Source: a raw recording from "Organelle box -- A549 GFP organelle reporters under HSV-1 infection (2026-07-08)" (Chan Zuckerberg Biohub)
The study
Live A549 human lung adenocarcinoma cells, each well carrying one GFP-tagged organelle marker, are filmed uninfected or infected with mCherry-tagged herpes simplex virus 1 (HSV-1) at MOI 3, on a spinning-disk confocal.

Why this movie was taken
It is one of 14 uninfected control fields for this marker, for comparison with 21 infected fields. Nobody chose it for what it shows, and it may be uneventful. Four panels show one field. Top left: GFP-tagged ATP1B3, a plasma membrane marker (maximum projection, which may not span the cells' whole depth). Top right: label-free phase, reconstructed from brightfield, one plane. Bottom left: the virus's mCherry channel, which would report infected cells, one plane; no virus was added here. Bottom right: Hoechst (DNA), one plane. Only 7 frames, every 3 h from 0 to 18 h, timed from virus addition to the infected wells; cells can move, divide or detach unseen between frames. 0.351 µm per pixel. Fluorescence is shown with gamma 0.7 at fixed contrast, and the brightest parts can saturate; bleaching, drift and focus are not corrected. Fields of one well may overlap and are not independent replicates.

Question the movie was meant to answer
Without virus, what do the cells, their nuclei and the ATP1B3 signal do over 18 h, as a baseline for the infected wells?

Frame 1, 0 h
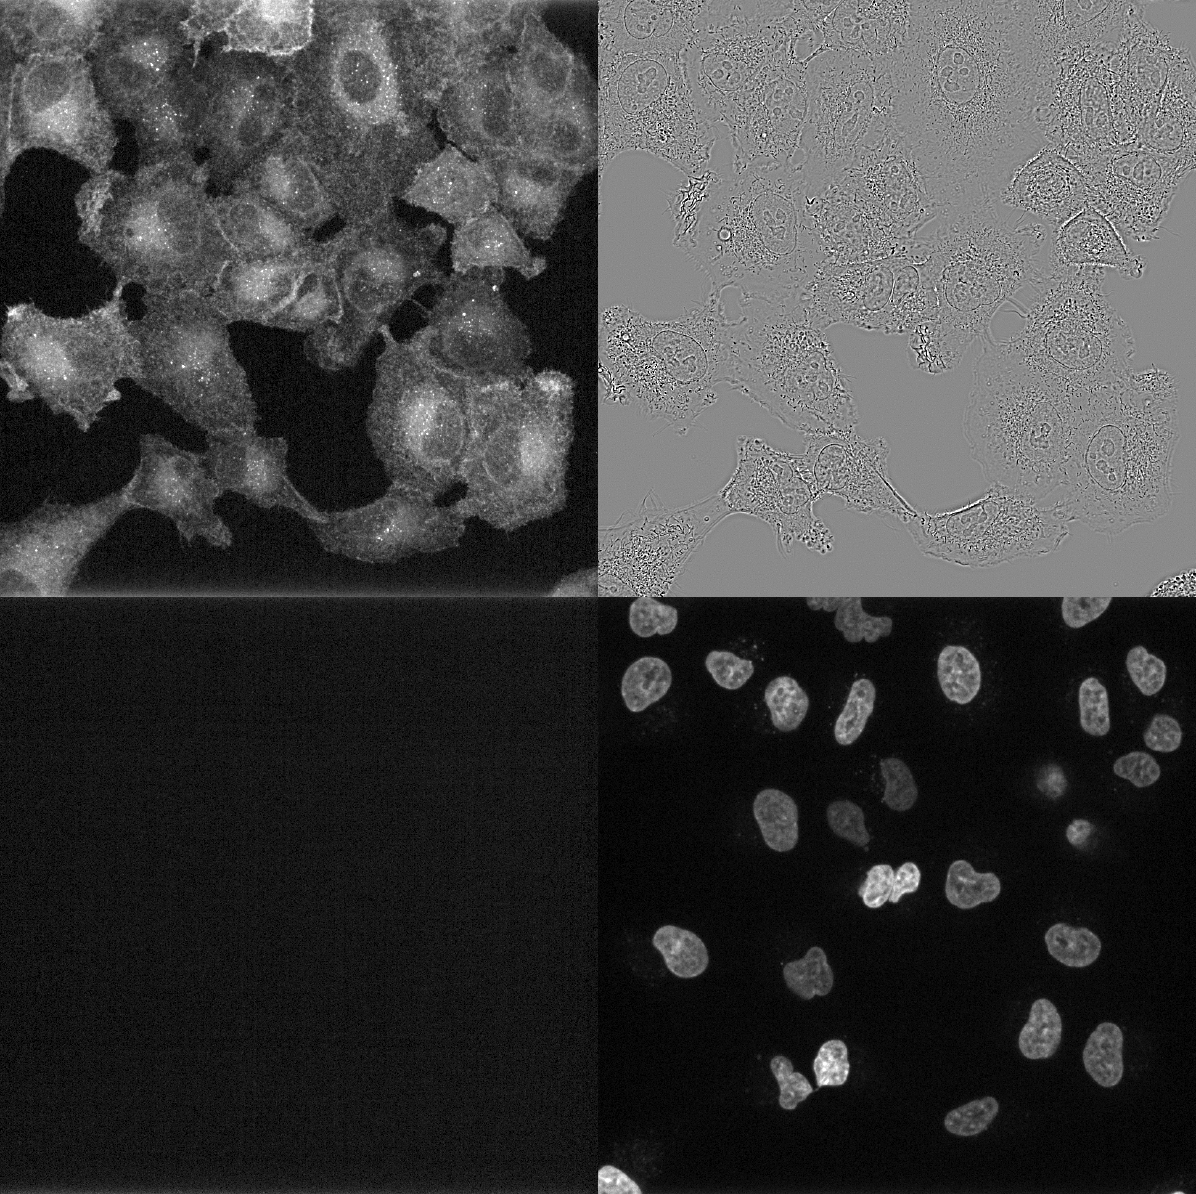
A549 cells, an epithelial-like lung adenocarcinoma line, are growing here as a subconfluent, patchy sheet, carrying a GFP tag on ATP1B3, the β3 subunit of the Na⁺/K⁺-ATPase. In cells generally, the β subunit pairs with the catalytic α subunit in the ER, which lets the pump pass through the Golgi to the plasma membrane [PMC8192048], where it exports three Na⁺ for every two K⁺ imported; endocytosis returns some of it inside. HSV-1 remodels nuclei, membranes and cell adhesion, so this virus-free field shows what the cells do on their own.

At the start the cells look healthy and well spread. ATP1B3 outlines several cell–cell contacts and is enriched in ruffled free edges, where folded membrane stacks up in projection. It also fills a hazy pool beside many nuclei, dotted with bright puncta, probably Golgi and endosomal cargo, though the projection cannot separate these from overlying surface membrane. Thin tethers linking neighbours across gaps suggest cells that are pulling apart or migrating. At the lower edge of the sheet, a fine DNA thread already joins two neighbouring nuclei, about 16 µm apart, probably a chromatin bridge from an unfinished separation. Other nuclei are mostly smooth or lobed with textured interphase chromatin, and phase shows distinct nucleoli; I see no clear mitotic figure. Two bright, abutting nuclei lie in small cells separated by an ATP1B3-rich boundary, possibly recent sisters. The mCherry channel is empty, as expected without virus.

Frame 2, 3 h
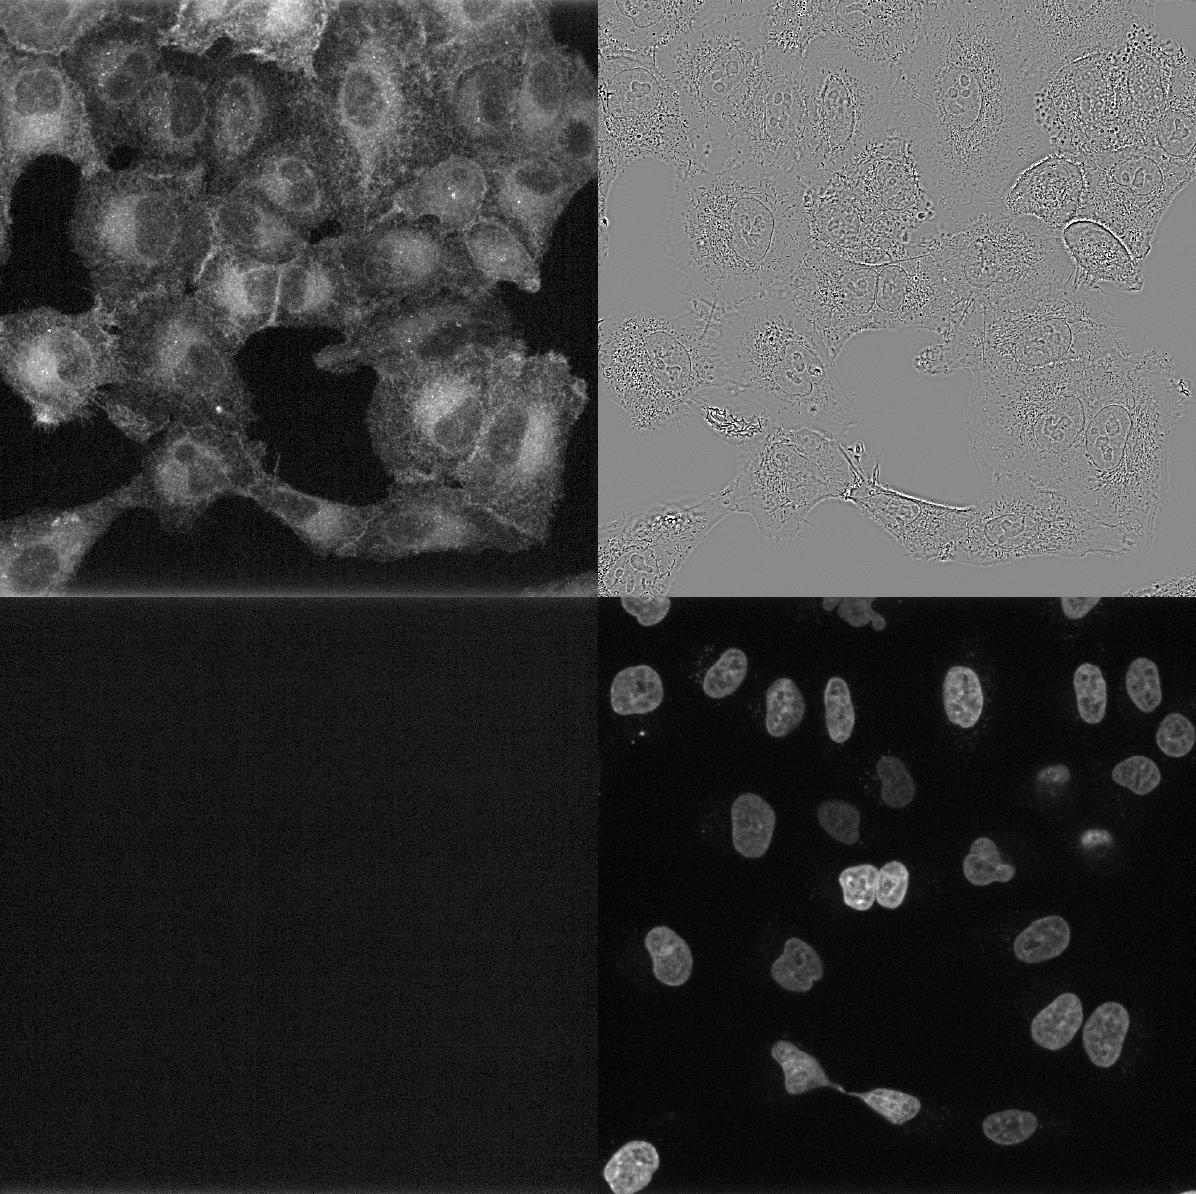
The two neighbouring cells at the lower edge of the sheet are pulling apart while a thread of DNA still joins their nuclei. Hoechst shows both nuclei drawn into teardrops pointing at each other, their centres now about 34 µm apart, against 16 µm at 0 h. This fits a chromatin bridge left when sister chromatids failed to separate fully in an earlier division; migration is probably what stretches it. The right-hand cell has elongated and now contacts the neighbour it was tethered to.

Elsewhere, the two cells with bright nuclei keep a straighter ATP1B3-rich boundary, with their perinuclear pools on opposite outer sides, fitting sisters. Two small cells on the right have retracted their edges and look thicker in phase, without condensed mitotic chromosomes. Nuclei stand out more darkly in ATP1B3 and fewer puncta show, though a focus shift or general dimming could explain both. mCherry stays empty.

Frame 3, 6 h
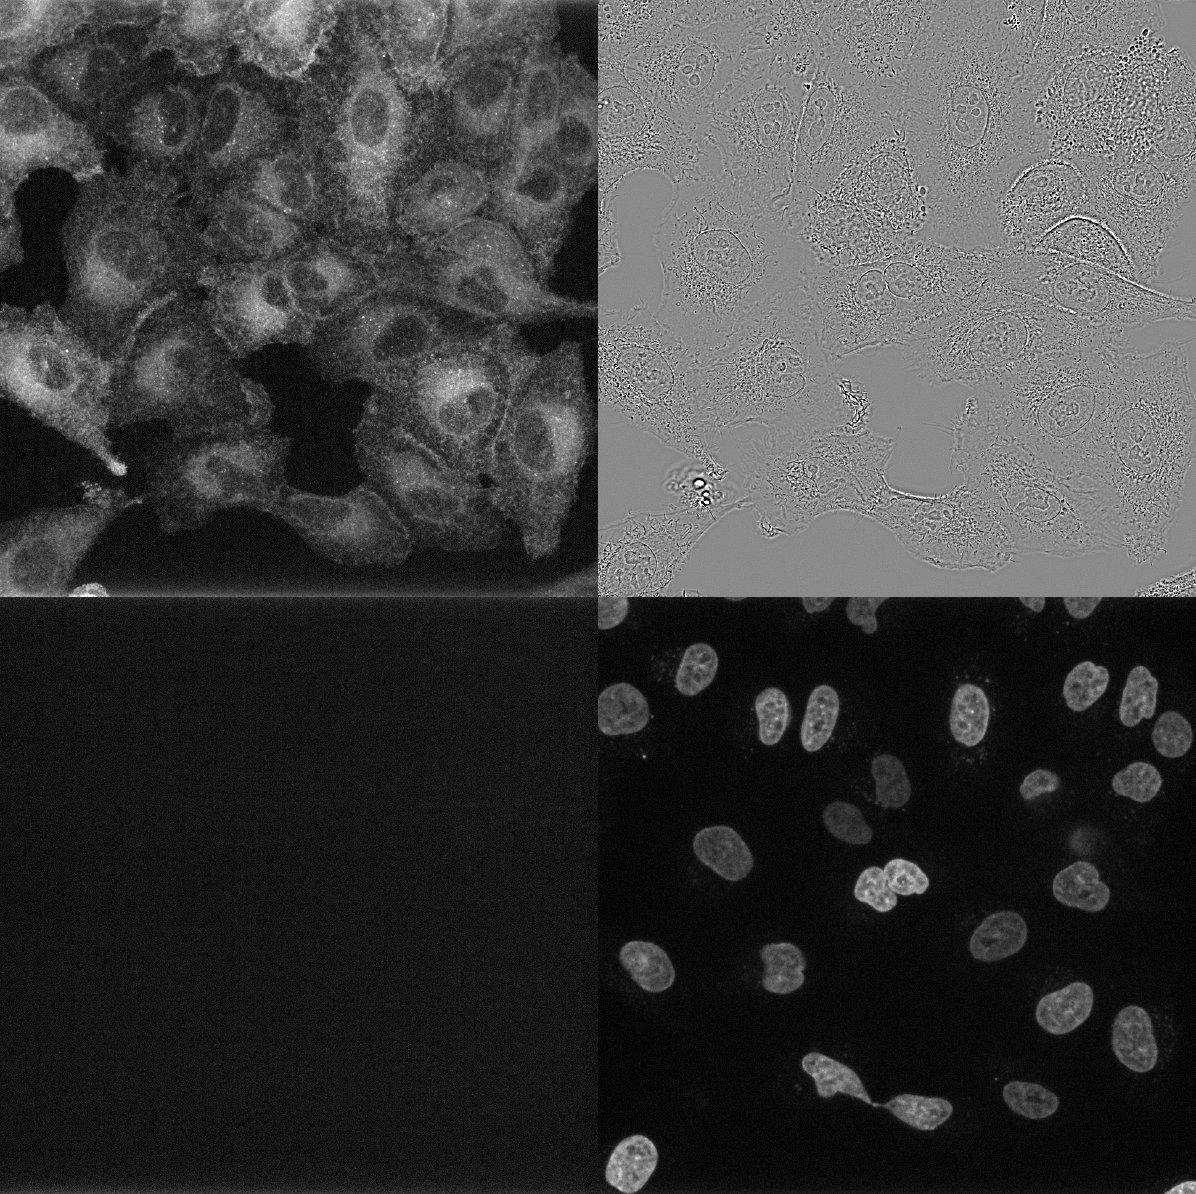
The sheet is rearranging by migration: cells slide past, and apparently beneath, one another. The cell with the lobed nucleus moved farthest: its nucleus travelled roughly 34 µm in 3 h, about 11 µm/h, to lie under or against one of the thick cells on the right. A long process reaches ahead of it in the direction of travel, beyond the thick cell, fitting a leading protrusion. That thick cell's nucleus has almost left the Hoechst plane while phase still shows its domed edge, so it is probably riding over the newcomer. The other thick cell's nucleus is sharper, consistent with partial respreading.

The chromatin bridge persists, but its nuclei are no farther apart: both moved about 10 µm the same way, so stretching has paused. The leftmost cell of the lower edge has lost its broad link to this pair, while the cell above it has drawn into a tapered shape with an ATP1B3-rich tip. Nearby vesicles without a nucleus are probably shed membrane.

Spreading neighbours narrow the central gap. The probable sisters remain tightly apposed along a now-curved boundary. I see no mitotic figure, and mCherry stays empty.

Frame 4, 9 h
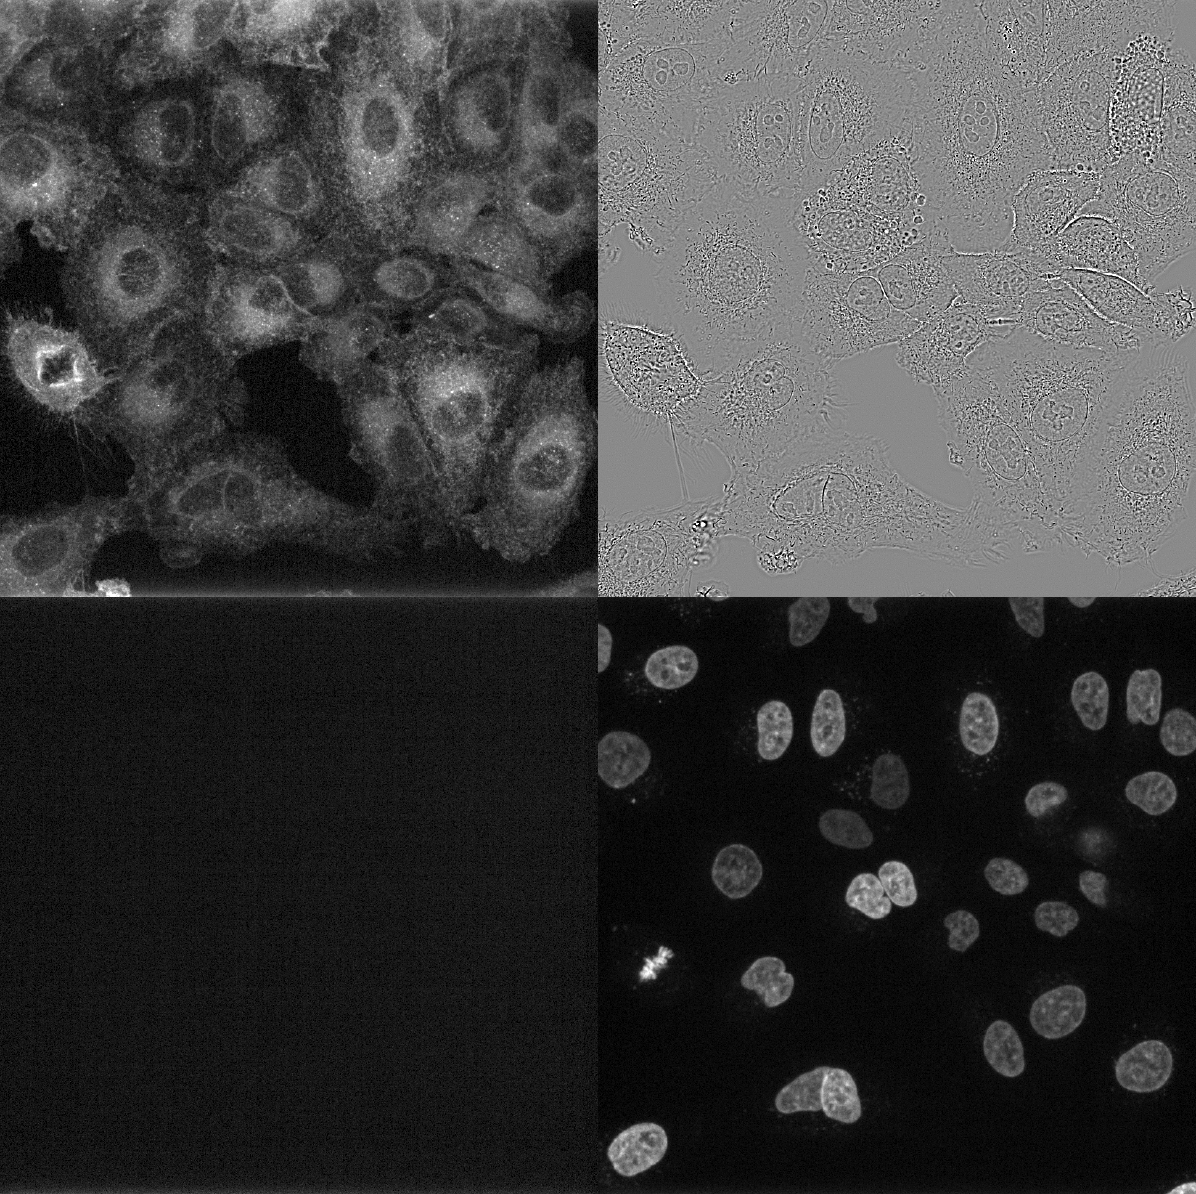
The field has become clearly proliferative. The tapered cell at the left edge of the sheet has entered mitosis: its Hoechst signal is a compact, ragged bar, fitting prometaphase or metaphase, and the cell has drawn in its tip and left thin retraction fibres. ATP1B3 frames the chromosome region brightly, probably because the spindle excludes internal membranes.

Two more divisions probably finished unseen on the right. Where the lobed nucleus and its neighbour to the lower left lay, there are now four smaller nuclei. A short phase-dense bar with an ATP1B3 spot joins the two lower cells, resembling a midbody.

The bridged nuclei have come back together and abut within what looks like one broad cell, with no visible DNA thread. The pair was probably never fully separated, so cytokinesis may have regressed into a binucleate cell, weakening the earlier reading of two cells parting; overlapping cells remain possible. mCherry stays empty.

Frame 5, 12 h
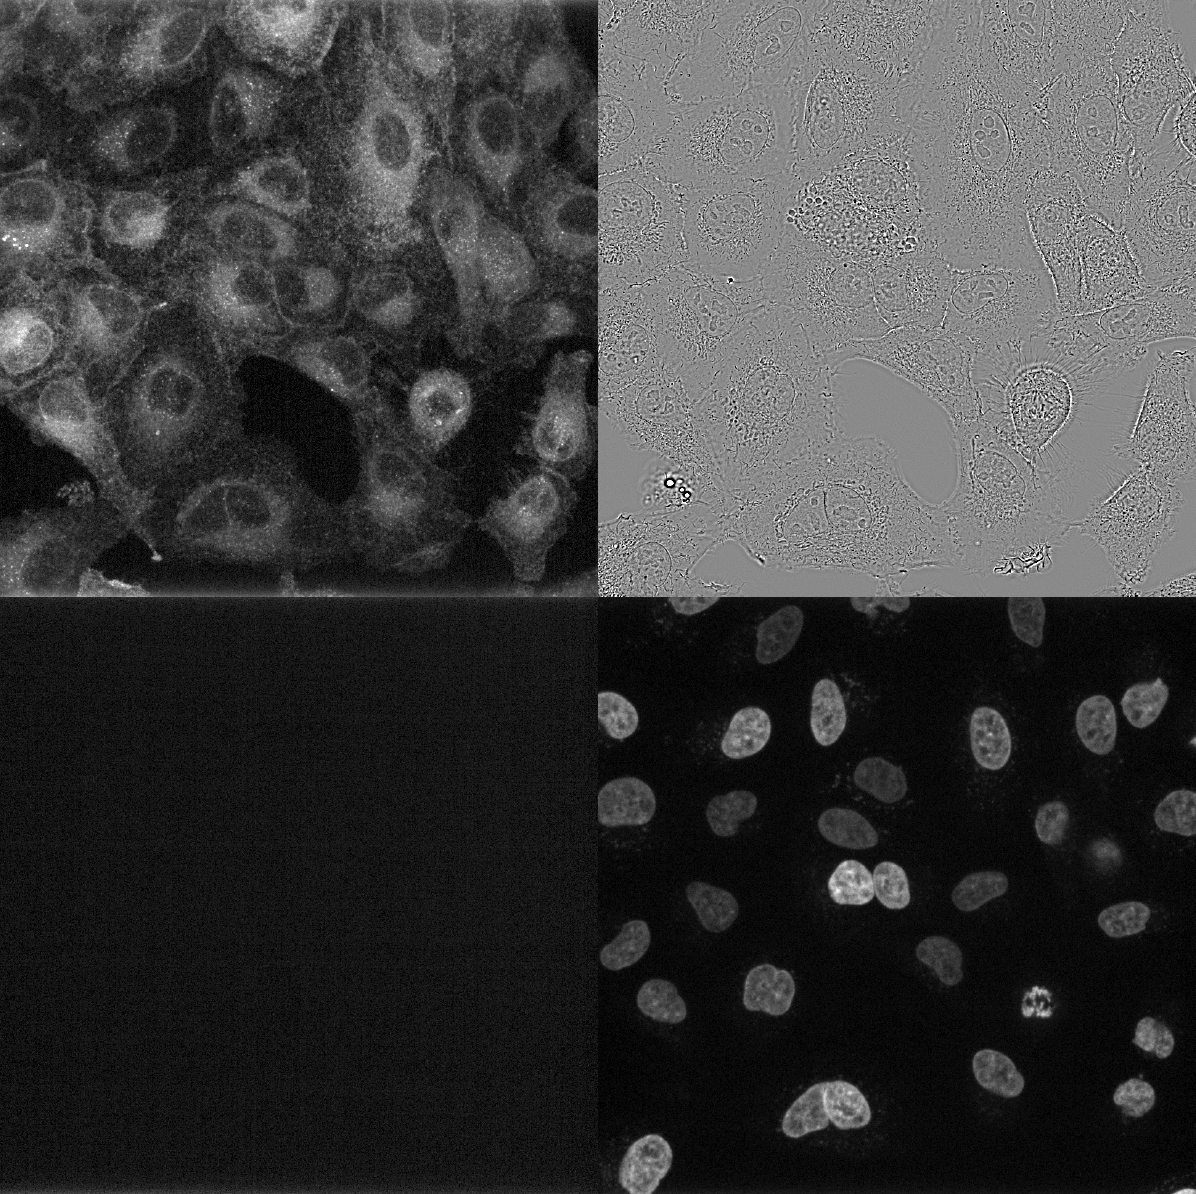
Division now dominates this virus-free field. The cell in mitosis at 9 h has probably finished: two smaller interphase nuclei lie where its chromosomes were, and one presumed daughter has already respread into a long process with an ATP1B3-rich tip. Two more divisions probably passed unseen. The large round nucleus above that cell has been replaced by two smaller ones, with a short ATP1B3-bright dash nearby that may be a midbody remnant. The large nucleus at the lower right has also given way to a pair in compact, separate cells.

Beside that pair, a formerly broad cell has rounded up, trailing retraction fibres. Its chromosomes form a ragged ring, fitting prometaphase, and ATP1B3 surrounds them. Such rounding, plus the incomplete respreading of daughters, explains the new space between these cells.

The formerly bridged nuclei still abut inside one shared outline, supporting a binucleate cell, although the ATP1B3 line between them could be nuclear envelope or plasma membrane. mCherry stays empty.

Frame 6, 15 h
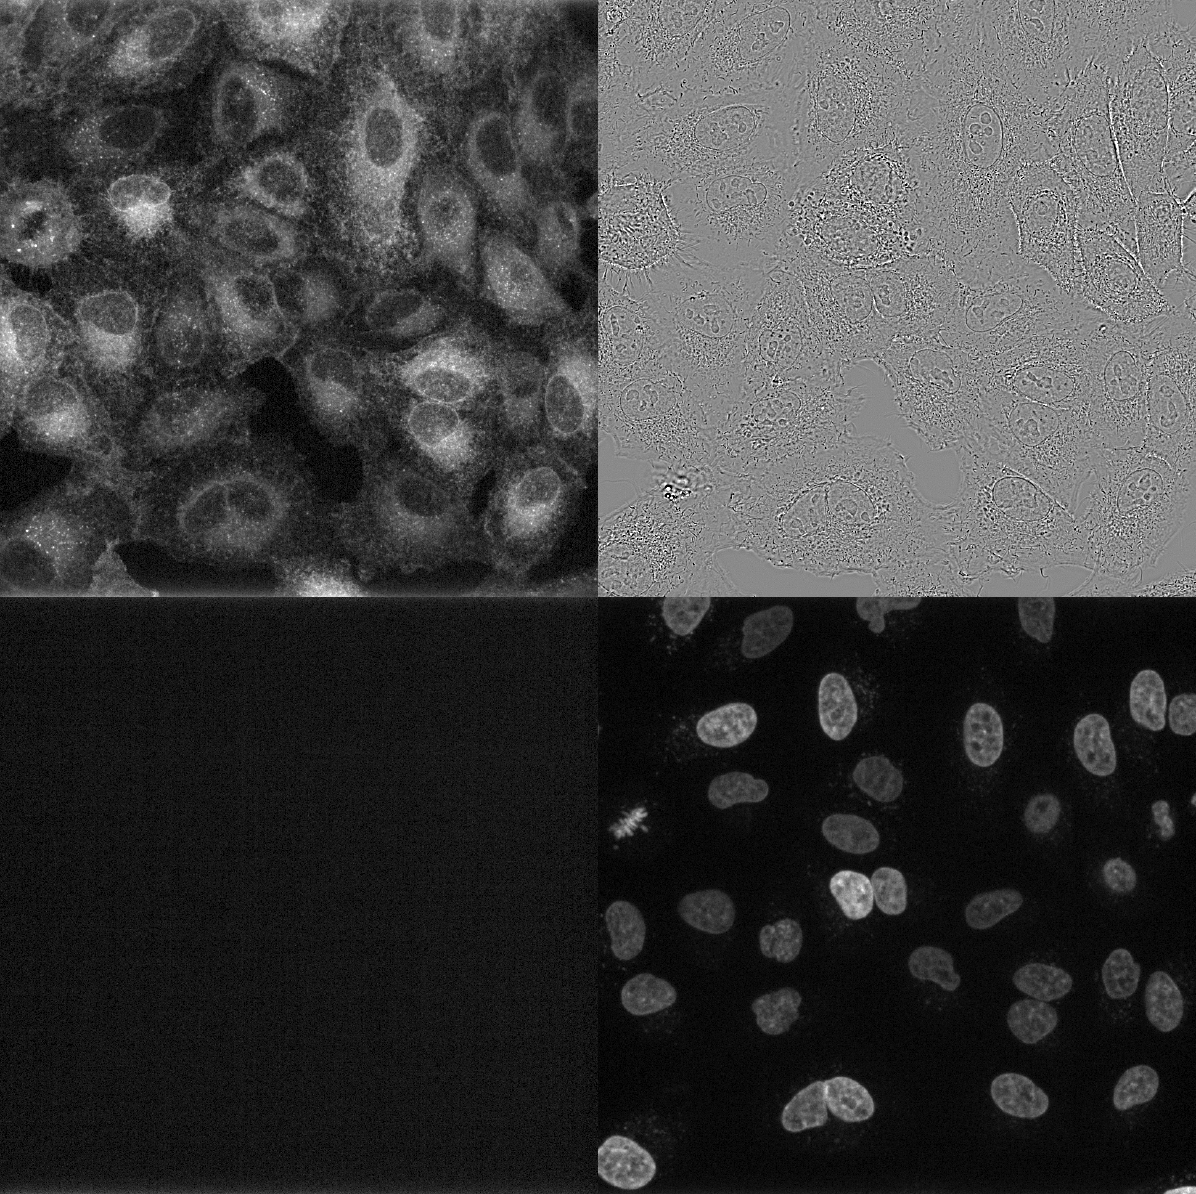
Proliferation continues without virus, and daughters are rejoining the sheet. The cell in prometaphase at 12 h has probably divided: two smaller interphase nuclei lie close together there, in respread cells whose ATP1B3-rich perinuclear pools sit on opposite outer sides, as in the earlier sisters. Together with respreading of the compact pair nearby, this has closed much of the open space. The large nucleus left of the central gap has also given way to two smaller ones, with a phase-dark spot between them that may be a midbody. At the right edge, a nucleus of over 200 µm² is replaced by a compact one of about 90 µm² with another cut by the border, probably one more division.

At the left edge, another cell has rounded and is held by retraction fibres. Its chromosomes form a ragged plate, fitting late prometaphase or metaphase, and exclude ATP1B3; the puncta beside them are probably vesicles.

ATP1B3 continues to rim single nuclei in many cells, as it has more faintly since the start, probably as protein in the nuclear envelope and ER. This favours nuclear envelope for the line between the still-abutting nuclei of the presumed binucleate cell. mCherry stays empty.

